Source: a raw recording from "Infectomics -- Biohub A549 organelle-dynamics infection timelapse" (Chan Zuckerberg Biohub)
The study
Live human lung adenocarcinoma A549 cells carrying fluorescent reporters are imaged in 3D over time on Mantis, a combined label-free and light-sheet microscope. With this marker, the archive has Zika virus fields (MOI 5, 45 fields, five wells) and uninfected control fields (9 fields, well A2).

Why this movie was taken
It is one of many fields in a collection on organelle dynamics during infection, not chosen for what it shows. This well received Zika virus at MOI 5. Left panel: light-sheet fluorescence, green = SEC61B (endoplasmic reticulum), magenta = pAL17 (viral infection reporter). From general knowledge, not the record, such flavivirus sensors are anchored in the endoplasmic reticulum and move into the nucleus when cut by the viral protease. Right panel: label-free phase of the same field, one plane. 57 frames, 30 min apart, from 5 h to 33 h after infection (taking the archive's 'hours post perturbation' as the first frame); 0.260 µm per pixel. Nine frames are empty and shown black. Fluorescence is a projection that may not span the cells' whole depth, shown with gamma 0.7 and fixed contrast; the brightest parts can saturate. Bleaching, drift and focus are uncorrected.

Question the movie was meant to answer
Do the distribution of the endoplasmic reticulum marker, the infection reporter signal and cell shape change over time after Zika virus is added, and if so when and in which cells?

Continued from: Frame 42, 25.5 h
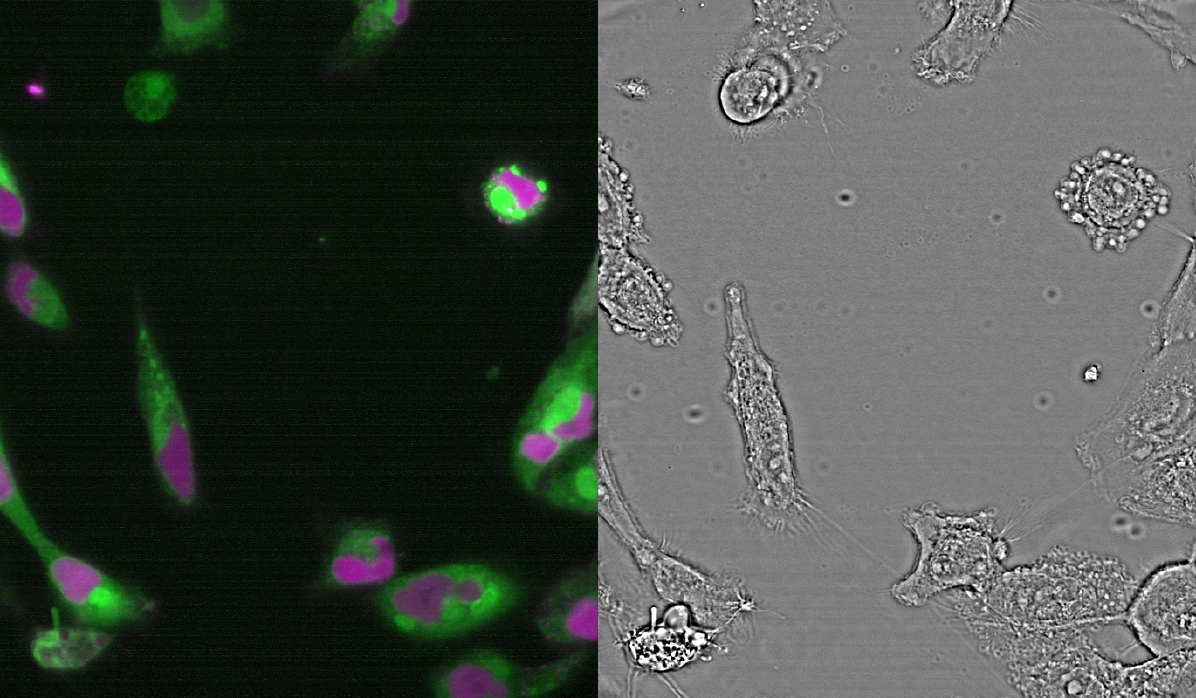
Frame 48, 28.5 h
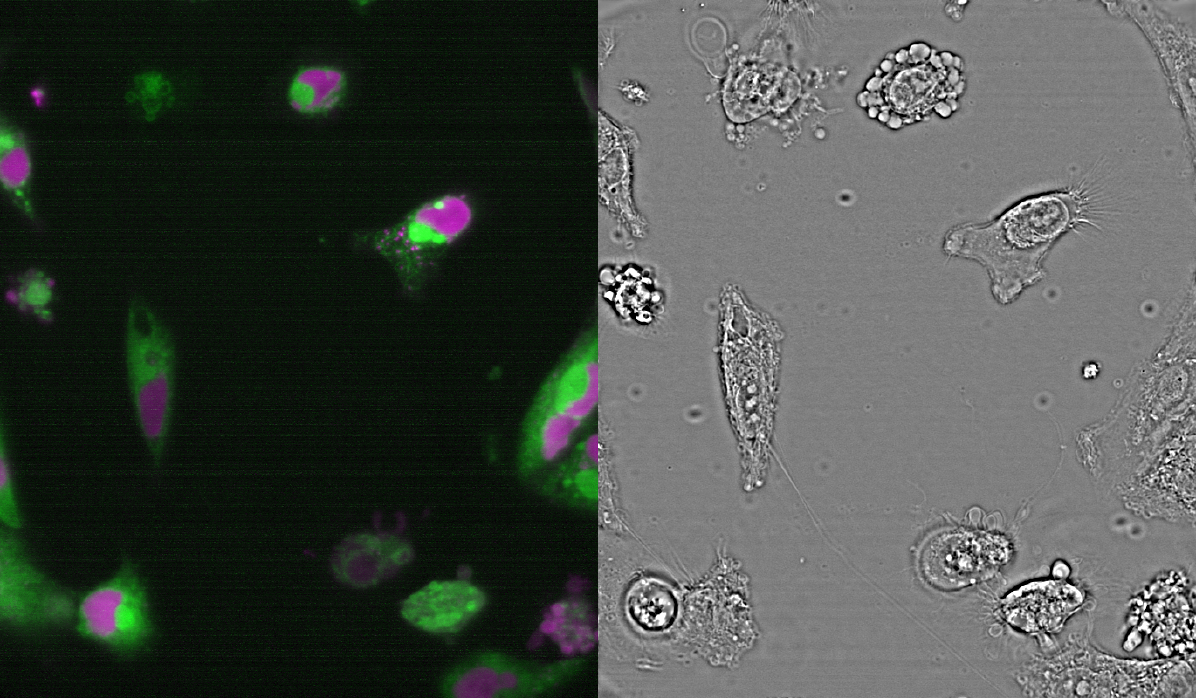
Death has become a cluster rather than isolated events: four more cells have probably died, all collapsing between about 26 and 27 h. The lower left-margin cell broke into grape-like blebs from 26 h, and its nuclear sensor was reduced to fragments. The notched cell stayed spread until 26.5 h, then fragmented by 27 h. It kept granular SEC61B but no sensor-positive nucleus, as expected if soluble sensor leaks out while membrane-bound ER protein stays. A lower-right cell broke into sensor-positive, SEC61B-poor bodies, while the notched cell's neighbour rounded, dimmed and swelled, suggesting membrane rupture. All four had sensor-rich nuclei before they died. In the notched cell the whole course was visible: nuclear sensor overtook the cytoplasm at about 15 h, ER condensed beside the nucleus over the same hours, and death followed some 12 h later. Zika-induced death is the likely explanation.

The ER-globule cell instead relaxed its blebs from 27.5 h and spread a front containing networked ER and sensor puncta. Its globules persisted beside a large, smooth, sensor-bright nucleus, so neither feature means imminent death. A newly arrived upper-edge cell remains heavily blebbed with an intact nucleus. The previously dead sphere burst by 26.5 h, leaving membrane bubbles and fading ER.

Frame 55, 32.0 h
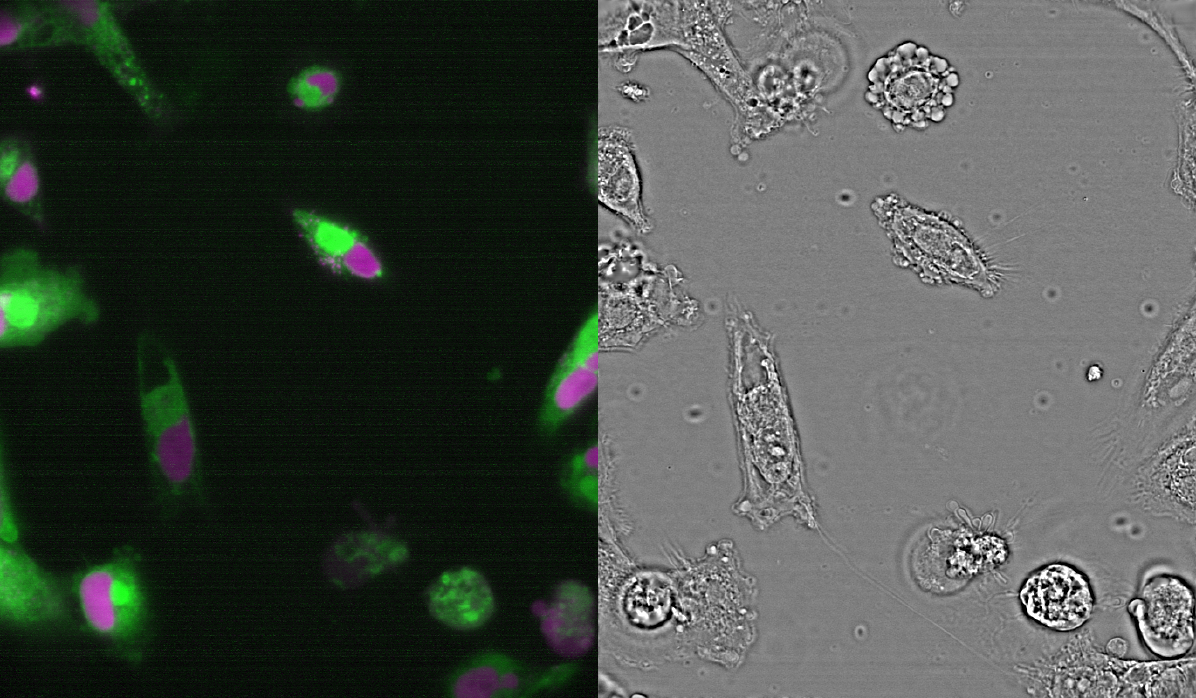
Survivors are condensing their ER while dead neighbours deteriorate. The ER-globule cell lost its front by 29.5 h and became a spindle; by 31 h its SEC61B clumps had gathered into one smooth mass, about nucleus-sized, with the sensor-bright nucleus pushed to the opposite end. In other work Zika ER clusters also merge and converge beside the nucleus (PMC10754076). The lower-left daughter keeps the compact ER mass in its nuclear notch; its nuclear sensor is still rising while its cytoplasm is nearly empty, a ratio near tenfold. Remodelled replication membranes are therefore the likeliest content of both masses, though aggregated SEC61B could contribute.

The lone spindle cell enlarged an ER-free space at one end, either a vacuole or a gap between two arms, while its other end widened into a ruffling front. Its sensor is faint but mostly nuclear.

The notched cell's corpse swelled into a sphere by 30 h, and the lower-right cell's fragments merged into smooth bodies, fitting secondary necrosis. The upper-edge blebbed cell's nucleus shrank and dimmed, so it is probably dying. An ER-rich cell spread over the left-margin remains by 31.5 h; engulfment is possible but unproven.

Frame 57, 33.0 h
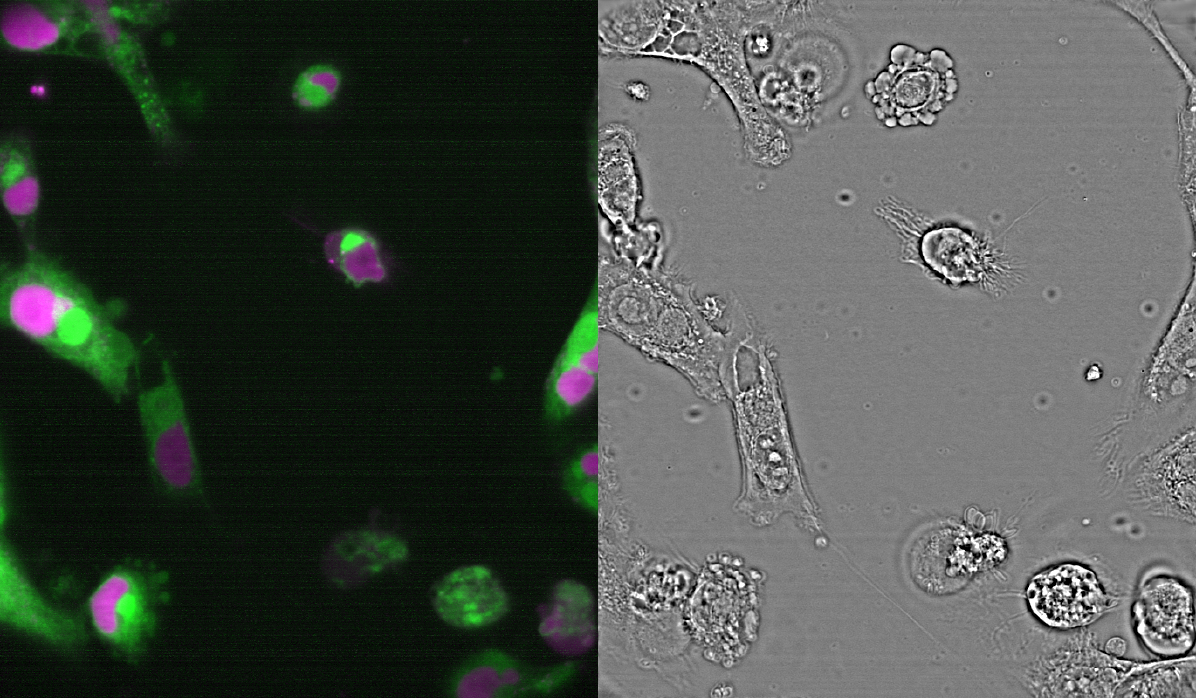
The ER-globule cell is now probably dying, after several earlier contractions it recovered from. By 32.5 h it had rounded, and by 33 h it was compact, with retraction fibres marking its former extent. Its nuclear sensor fell by about 40% in half an hour and the nucleus became angular while diffuse sensor filled a bulge beside the ER mass, as expected if the nuclear barrier is leaking. Mitotic entry or simple deformation remains possible.

The left-margin cell moved inward and touched the spindle cell, exposing an intensely sensor-positive nucleus beside a spherical SEC61B mass, with sensor-rich material between them. Two matching phase profiles support a real compartment. The lower-left cell also blebbed as its nucleus curved around its ER mass.

Across the movie the sequence is now clear in cells followed from the start: sensor began moving into nuclei at about 9.5 to 10 h in the first cells and by about 15 h in later ones, ER condensed beside those nuclei from about 9.5 h onward, and deaths began around 22.5 h, some 12 h after the shift in the two best-tracked cells. Uninfected fields show dividing and contracting cells but no such nuclear shift, so it is not simply marker expression, although a few infected cells outlived it to 33 h.

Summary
SEC61B marks the membrane where Zika virus builds its replication sites, and pAL17 reports viral protease activity if cutting sends it to the nucleus. From 5 to 8.5 h these A549 cells migrated, contracted and divided with the sensor mainly cytoplasmic. From about 9.5 h the sensor moved into nuclei, cell by cell: nuclear-to-cytoplasmic ratios near 0.5-0.8 at 5 h passed 1 between 9.5 and 15 h and reached 4-5 or more by 22 h. ER gathered into juxtanuclear masses or several globules in the same cells. Divisions at 6.5-7.5 h, probably 10.5-11.5 h, and twice at 19-20.5 h show that mitosis continued. Probable deaths began at 22.5 h and clustered at 26-27 h. By 31-33 h several survivors held compact ER masses against sensor-rich nuclei.

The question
Yes for the sensor, probably for the ER, and partly for shape. The sensor shift starts at 9.5-10 h in the crescent-ER lower-group cell, the right cluster, the upper-edge sensor-rich cell and the lower-left cell, and only at about 12.5-15 h in the notched cell, the spindle and the upper cell of the lower-left pair. An ER-anchored Zika sensor first reached A549 nuclei at 8-9.5 h in other work (PMC5850402). Two other infected wells show the same shift; two uninfected fields do not. Compact ER masses also looked absent there, but by eye only. The lower-left and notched cells died about 12 h after their nuclear shift, whereas the crescent-ER cell survived to 33 h. Migration, ruffling and reversible blebbing are not infection-specific. Ratios come from displayed projections and are approximate, controls share one well, and one dying cell had no measurable sensor.

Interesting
1. Two cells whose nuclei already held over twice the cytoplasmic sensor entered mitosis at 19-20 h and completed it. Nuclear sensor dispersed and returned within about 1-2 h, and one daughter quickly condensed its ER. Protease activity therefore does not block division here. I am confident of the divisions, less that both cells carried replicating virus. Test: stain daughters for NS3 or double-stranded RNA, and repeat with a protease inhibitor and an uncleavable sensor.

2. Cells blebbed and contracted, then spread and migrated again, some repeatedly. Uninfected cells at free edges also bleb and contract reversibly, so blebbing alone marks neither infection nor death; lasting collapse with loss of the nucleus does. I am confident it reverses. Test: compare frequencies at matched density, add a ROCK inhibitor, and image a membrane-integrity dye.

3. At 33 h, an upper-left cell contains large clear compartments separated by thin, SEC61B-positive partitions. ER-derived vacuolation is plausible, and Zika causes paraptosis-like vacuolation in other work (PMC6971992). Confidence is low; endosomal vacuoles could look similar. Test: use luminal-ER and endosome markers, viral NS3 staining, and correlative electron microscopy.

